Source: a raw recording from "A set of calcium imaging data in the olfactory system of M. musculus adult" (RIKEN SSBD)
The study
In vivo two-photon GCaMP imaging of the adult mouse olfactory system, from sensory neurons to mitral/tufted cells, comparing activity during nasal airflow and during odors at several dilutions.

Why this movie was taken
It is one of several recordings with the same odor label, not chosen for what it shows. A living, tracheotomized mouse expresses the calcium sensor GCaMP3 in olfactory bulb mitral/tufted cells (dendrites in glomeruli, inferred). Octylamine 1:100 (inferred from the file label) is given for 12 s. Stimulus times are not recorded; onset near 55 s is inferred from signal timing in sampled trials of the series. Artificial sniffing runs at one cycle per 0.6 s (inferred). Both panels show the same 509 x 24 µm strip, 0.66 µm per pixel. Top: fluorescence (gray). Bottom: dF/F against the mean of 48-53 s: black no change, red +30%, yellow +80%, white +150% or more, blue -25%, cyan -50%; 4 µm blur, detector offset not subtracted. 264 frames, 0.106 s apart, each the mean of 3 scans, cover 48.0-75.9 s of an approximately 81 s recording. No motion or bleaching correction; movement can mimic change.

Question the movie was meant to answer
Does fluorescence along this strip change around the odor exposure and, if so, where, when and in which direction?

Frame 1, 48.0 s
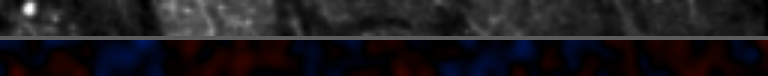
Mitral and tufted cells, the output neurons of the olfactory bulb, are being filmed here through GCaMP3, which brightens when calcium enters them. Each typically sends an apical dendrite into one glomerulus, where axons of sensory neurons sharing an odorant receptor release glutamate onto its tuft. Periglomerular and short-axon cells, known from other work, restrain both the axon terminals and the tufts, so an odor can excite some glomeruli and suppress others. Because the mouse breathes through a tracheotomy, artificial sniffing alone sets nasal airflow, and airflow itself can drive some sensory neurons. Octylamine will test which tufts along the strip gain or lose calcium above that rhythm.

For now the cells appear to be at rest, before the inferred odor onset. One brighter territory about 80 µm wide, crossed by fine processes, is probably a glomerulus filled with labelled dendrites; darker gaps may be its borders or blood vessels, and the compact bright spot near one end could be a cell body. This brightness mixes sensor expression with resting calcium, so it does not show which cells are active. Weak rises and dips are scattered along the strip, including within the bright territory, and fit noise, slight movement or ongoing activity better than an organized response.

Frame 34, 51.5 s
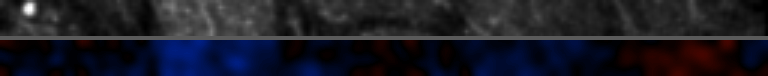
The mitral and tufted cell tufts are pulsing with the artificial sniff before any odor arrives. Calcium signal in the bright territory rises and falls by about 9% either side of its mean once every 0.6 s, matching the inferred sniff period. The dimmer territory, roughly 90 µm wide, follows with about 5%, and the stretch around the compact spot with about 3%. Their peaks fall within 0.1 s of one another, so one shared rhythm reaches them. The stretch between the bright and dimmer territories and the tufts toward the far end show little of it. Across cycles no territory gains or loses calcium.

This organization revises the earlier reading of scattered noise. Airflow alone is known to lock sensory neurons and their target cells to the sniff, at least partly through mechanosensitivity (PMC7378796), and a glomerulus would inherit that from its own receptor. The bright and dimmer territories are therefore probably airflow-sensitive, and the others much less so. Traces of odor in the carrier air could also contribute. Tissue movement is a weaker explanation, because landmarks hold position and neighbouring territories do not pulse. A dip below baseline here is simply the trough of a cycle, not inhibition by odor.

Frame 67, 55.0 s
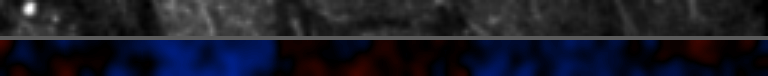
The mitral and tufted cells keep following the sniff, and no odor-like response appears up to 55.0 s. The bright territory's tufts still swing about 9% either side of their mean and the dimmer territory's about 6%. Their average over each sniff stays within about 3% of baseline. The lower calcium at 55.0 s in the bright territory, about 9% down, is the trough of an ordinary cycle and no deeper than earlier ones.

The far area and the stretch between the two pulsing territories remain near baseline, without a clear rhythm. So the territories differ lastingly in how strongly airflow drives them, as expected if their sensory neurons differ in mechanical sensitivity, though different ongoing inhibition could produce the same contrast. The steady means also argue against appreciable bleaching or focus drift before the odor, which makes this a useful resting state for judging what follows.

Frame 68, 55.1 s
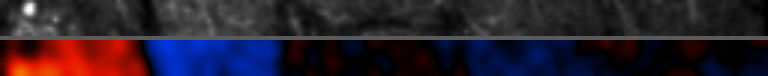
The mitral and tufted cells of one probable glomerulus, around the compact bright spot, have abruptly taken up calcium: within one 0.1 s frame, a stretch about 90 µm wide goes from near baseline to about 25% above it, well beyond its usual 3% sniff-linked swing. The rise fills this stretch and stops at the dark gap before the bright territory, as expected if many tufts sharing one receptor input depolarize together. Octylamine arriving on a sniff is the likely trigger, though the onset time was itself inferred from such signals. Landmarks stay in place and the rest of the strip does not jump, so movement is an unlikely cause.

The compact spot changes little relative to the tufts around it; it may be a cell that is not recruited, or one with high resting fluorescence. The bright territory's tufts were already in the falling part of their sniff cycle and reach about 16% below baseline, only slightly past their earlier troughs. That is too small an excess to call suppression yet.

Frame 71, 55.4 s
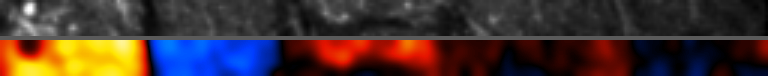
The odor response is spreading to a second group of mitral and tufted tufts while the first, around the compact spot, keeps loading calcium. The first climbs steeply to about 75% above baseline by 55.3 s, then slows near 80%, with places near 90%. The second, beyond the bright territory, stays near baseline until 55.2 s and reaches roughly 20-40% at 55.4 s. Its roughly 0.2 s lag, within one sniff cycle, recurs in three repeat recordings of this odor, so it is a stable property of the circuit; receptor kinetics, odor absorption along the nose or local inhibition could set it. Its response skips the bright territory, which argues against calcium simply spreading from neighbour to neighbour. The dark band beside it barely changes and may be a vessel or glomerular border.

The bright territory's tufts keep losing calcium, reaching 25-30% below baseline, at the moment when their airflow rhythm should have brought the next peak. They have therefore lost their sniff-driven excitation as the neighbours rise. Lateral inhibition of these tufts or of the sensory terminals that feed them is plausible; octylamine silencing their sensory neurons would look the same. The dimmer territory shows only its usual small sniff-linked peak.

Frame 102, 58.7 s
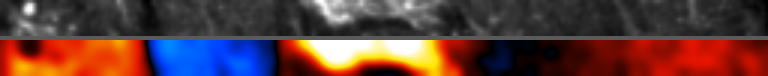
The odor-driven map is re-weighting while octylamine presumably continues: the second group of tufts overtakes the first. Its calcium pauses near 30% above baseline until 55.7 s, then rises to about 140% by 56.1 s, one sniff after its first step. Two discrete steps suggest input that builds from sniff to sniff, rather than slow sensor kinetics. It stays near or above 150%, where the dF/F scale saturates, and its raw fluorescence peaks near 57 s and eases afterwards.

The first group follows every sniff, swinging about 13% either side of a mean near 65%. That mean slips to about 55% after 57.5 s, perhaps through sensory adaptation or growing inhibition; the lower value at 58.7 s is a trough.

The bright territory's tufts sit about 30% down, easing to 25%, and their 9% airflow rhythm has vanished. Both their resting calcium and their response to airflow are cut, as expected if excitation no longer reaches them, although a sensor floor could also flatten the rhythm. In other work, suppressed mitral/tufted calcium was nearly always paired with reduced glutamate input (PMC8059884), so suppression upstream of the tufts is as likely as direct inhibition of them.

Tufts toward the far end, near baseline until about 57 s, rise gradually to 20-25% by 58.7 s, as late excitation or release from inhibition. The dimmer territory stays near baseline with its rhythm intact.

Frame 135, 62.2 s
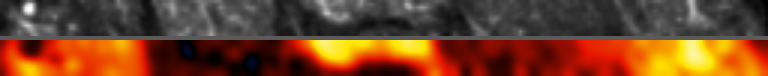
The bright territory's mitral and tufted tufts are escaping suppression although octylamine is presumably still on. Their mean climbs from about 25% below baseline at 58.7 s to slightly above it by 62 s, and their airflow rhythm grows back alongside, from about 2% to 6-7% either side. The loss was therefore transient, and the parallel return of level and rhythm suggests that sniff-driven excitation is reaching them again. Fading local inhibition or recovering sensory input could explain this. The second group's decline, from about 140% to 70-75% on average, might relieve inhibition, but the two trends only coincide.

The far-end tufts become a third strong responder, rising from 15-25% to about 65%, and near 100% around a process that brightens in place. They now pulse with the sniff, which they barely did before the odor. That makes late recruitment likelier than focus drift, by excitation that builds over sniffs or by disinhibition.

The dimmer territory's tufts also begin to gain, from about 5% to 20%, still in step with the sniff. The first group dips to a mean near 48% around 59-60 s and returns to about 55%, swinging about 15% either side with each cycle. One odor thus produces a pattern that keeps changing within a repeated sniff, and neither bleaching nor uniform drift explains it.

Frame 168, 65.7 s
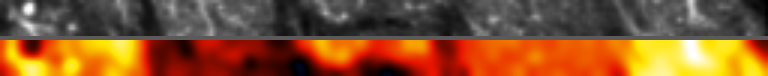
The mitral and tufted cells of the dimmer territory are being recruited steadily as the odor continues. Their mean calcium goes on climbing, from about 20% above baseline at 62.2 s to about 40% by 65.7 s, and their sniff-linked swing nearly doubles from its pre-odor size to about 10% either side. Quick steps along the way are single sniffs. A rise that fills the territory while its processes stay in place is expected if tufts sharing one glomerular input are driven harder on each cycle.

The bright territory's tufts hold about 10-15% above baseline and have regained their full pre-odor rhythm, about 9% either side. The far-end tufts climb to about 95%, and about 125% around their bright process. The first group's mean recovers from about 55% to 75% while swinging about 17% with each sniff. Recovery with odor presumably still on suggests relief from inhibition or stronger drive, rather than receptor adaptation alone. The second group drifts down to about 40-45%; less lateral inhibition from it could help its neighbours, but this is only a coincidence in time.

All five territories now pulse, but not together: the first group, bright and dimmer territories peak within 0.1 s of one another, and the second group and far-end tufts about 0.2 s later in the 0.6 s cycle. Repeat recordings show the same order. Timing within the sniff therefore distinguishes glomeruli as well as strength does.

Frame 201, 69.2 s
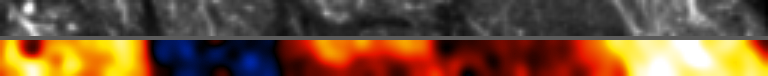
The mitral and tufted cells switch state as the octylamine ends. The dimmer territory's tufts peak near 60% above baseline at 66.8 s, then collapse to about 5-10% between 67.0 and 67.6 s, and the bright territory falls from above baseline to about 15% below. In three repeat recordings these falls also come about 12 s after the first response, the length of the exposure, so they are very probably an odor-off response.

The sniff rhythm changes at the same moment. The first group keeps a mean near 70% but its swing drops from about 17% to 3%: its tufts stay loaded with calcium without following the sniff, as if a tonic drive had replaced the odor in each inhalation. The bright territory's rhythm is also small, about 3% against 9% before the odor, so this is renewed suppression rather than a return to rest.

The far-end tufts rise further, to about 130%, with patches past 150%, fastest just after the collapse; release from inhibition is a plausible cause. The second group reaches about 75% at 67.1 s, falls to about 10% by 67.9 s, then rebounds in sniff-sized steps to about 60% at 69.0 s.

A diagonal process becomes visible in the dimmer territory because it holds its calcium for over a second longer than the neuropil around it. It appears at the same point in the repeats, so a chance focus shift is unlikely; it may belong to a cell that stays active after odor-off.

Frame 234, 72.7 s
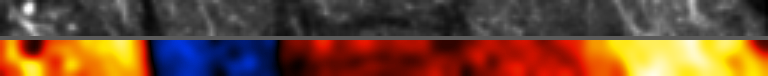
The mitral and tufted cells remain strongly engaged about 5 s after the odor's probable end, so the network has not reset. The second group completes a rebound: its tufts reach about 90% above baseline on two successive sniffs, at 69.5 and 70.0 s, then fall to about 20% by 72.7 s, pulsing with the sniff throughout. The same rebound appears in three repeat recordings. Falling odorant may pass back through the range that excites these sensory neurons best, or inhibition built up during the odor may wear off first.

The first group's tufts hold a mean near 70% with almost no sniff rhythm, and the far-end tufts ease from about 130% to 105%. GCaMP3's decay, though slow, is too fast to explain such a plateau, so these cells probably still receive drive. Because it is not tied to inhalation, odorant retained in the mucus or persistent local excitation fits better than odor still arriving in the air.

The dimmer territory regains calcium, from about 10% to 25%, with its sniff rhythm back near its pre-odor size. Its collapse therefore ended a strong odor drive without silencing it. The bright territory's tufts stay suppressed, sinking slightly from about 5% to 10% below baseline, with a rhythm of only about 2%. Continued inhibition or weakened input could both hold them there. Processes stay in place and the repeats agree, which argues against drift or bleaching.

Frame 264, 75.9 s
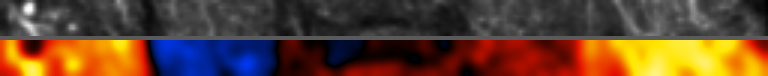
The mitral and tufted network is winding down unevenly about 9 s after the odor's probable end. The second group's tufts have almost stopped responding: their calcium slides from about 20% above baseline to near it, with one small patch slightly below at the end, and their sniff rhythm fades with it. The dimmer territory slips to about 15-20%, still pulsing about 4% with each sniff. The first group eases from about 65% to 55% and the far-end tufts from about 105% to 80-85%. These declines take seconds, slower than GCaMP3 decay alone, so drive is probably fading as lingering odorant clears or persistent excitation weakens. Because they now run in one direction, slight bleaching or focus drift could contribute.

The bright territory's tufts sink a little further, from about 10% to 16% below baseline, and their airflow rhythm remains about a quarter of its pre-odor size. They have not returned to their resting state, which had a mean at baseline and a strong rhythm. Since the second group is nearly quiet, its activity is unlikely to be what holds them down; inhibition tied to the territories that stay active, or lasting loss of their own sensory drive, fits better. The strip has not reset by this last frame.

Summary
Mitral and tufted cells carry odor information out of the olfactory bulb. Their tufts receive sensory input in glomeruli, while local interneurons can restrain them. GCaMP3 reports their calcium, an indirect measure of activity. Before the odor, tufts in the bright and dimmer territories already pulsed with the 0.6 s artificial sniff around a steady mean, probably driven by airflow. At 55.1 s the first group, around the compact spot, abruptly gained calcium. The second followed 0.2 s later, stepped up on the next sniff and passed 150% above baseline by about 56.5 s. The bright territory sank to about -30% and lost its sniff rhythm. The response then shifted: the second group declined, the bright territory recovered level and rhythm by about 62-64 s, and the far-end and dimmer territories ramped up over many sniffs. At about 67 s, 12 s after onset, the dimmer and bright territories dropped within a second, the first group stayed high but stopped following the sniff, the far-end tufts rose to about 130%, and the second group fell, then rebounded to about 90% near 69.5-70 s. By 75.9 s the second group was near baseline, but the first and far-end groups remained elevated and the bright territory suppressed. Differing input, inhibition and adaptation probably shaped this sequence.

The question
Yes: fluorescence changes around the inferred exposure, in both directions and by territory. The first group rises at 55.1 s and the second by 55.4 s; the far-end tufts climb from about 57 s to 69 s and the dimmer territory from about 58 s to 67 s. The bright territory falls from 55.1 s, recovers by about 61.5 s and falls again at 67 s. Its mean was flat before onset, so this suppression is linked to the odor period. Three repeat recordings show the same sequence, with onset and the later drop always about 12 s apart, the length of the exposure. That makes stimulus timing less circular, and chance drift or bleaching an unlikely main cause. No air-only trial was compared, so the movies do not prove that octylamine itself, rather than valve switching or a flow change, caused each response. The strip does not reset by the end.

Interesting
1. Glomeruli differ in timing on two scales. They peak seconds apart across the exposure, and within each sniff the second group and far-end tufts peak about 0.2 s after the others. Both orders repeat across four trials, so I am confident of them, but not of their cause. Several dilutions and simultaneous imaging of sensory terminals would separate input from bulb processing.

2. The bright territory loses both its calcium level and its airflow rhythm at odor onset, regains both during the odor, then loses them again at its end. Odor may gate off airflow-driven excitation, by inhibition or by silencing the sensory neurons. The changes are clear; the site is open. Imaging glutamate or sensory terminals in this glomerulus, with local GABA-receptor block, would test it.

3. After odor-off, the first group keeps high calcium with almost no sniff rhythm, whereas the second falls and then rebounds on successive sniffs. Retained odorant, persistent excitation or release from inhibition could explain these. Both recur in the repeats; their cause is a guess. Stopping the artificial sniff at offset, with the odor concentration logged, would show which activity needs airflow.

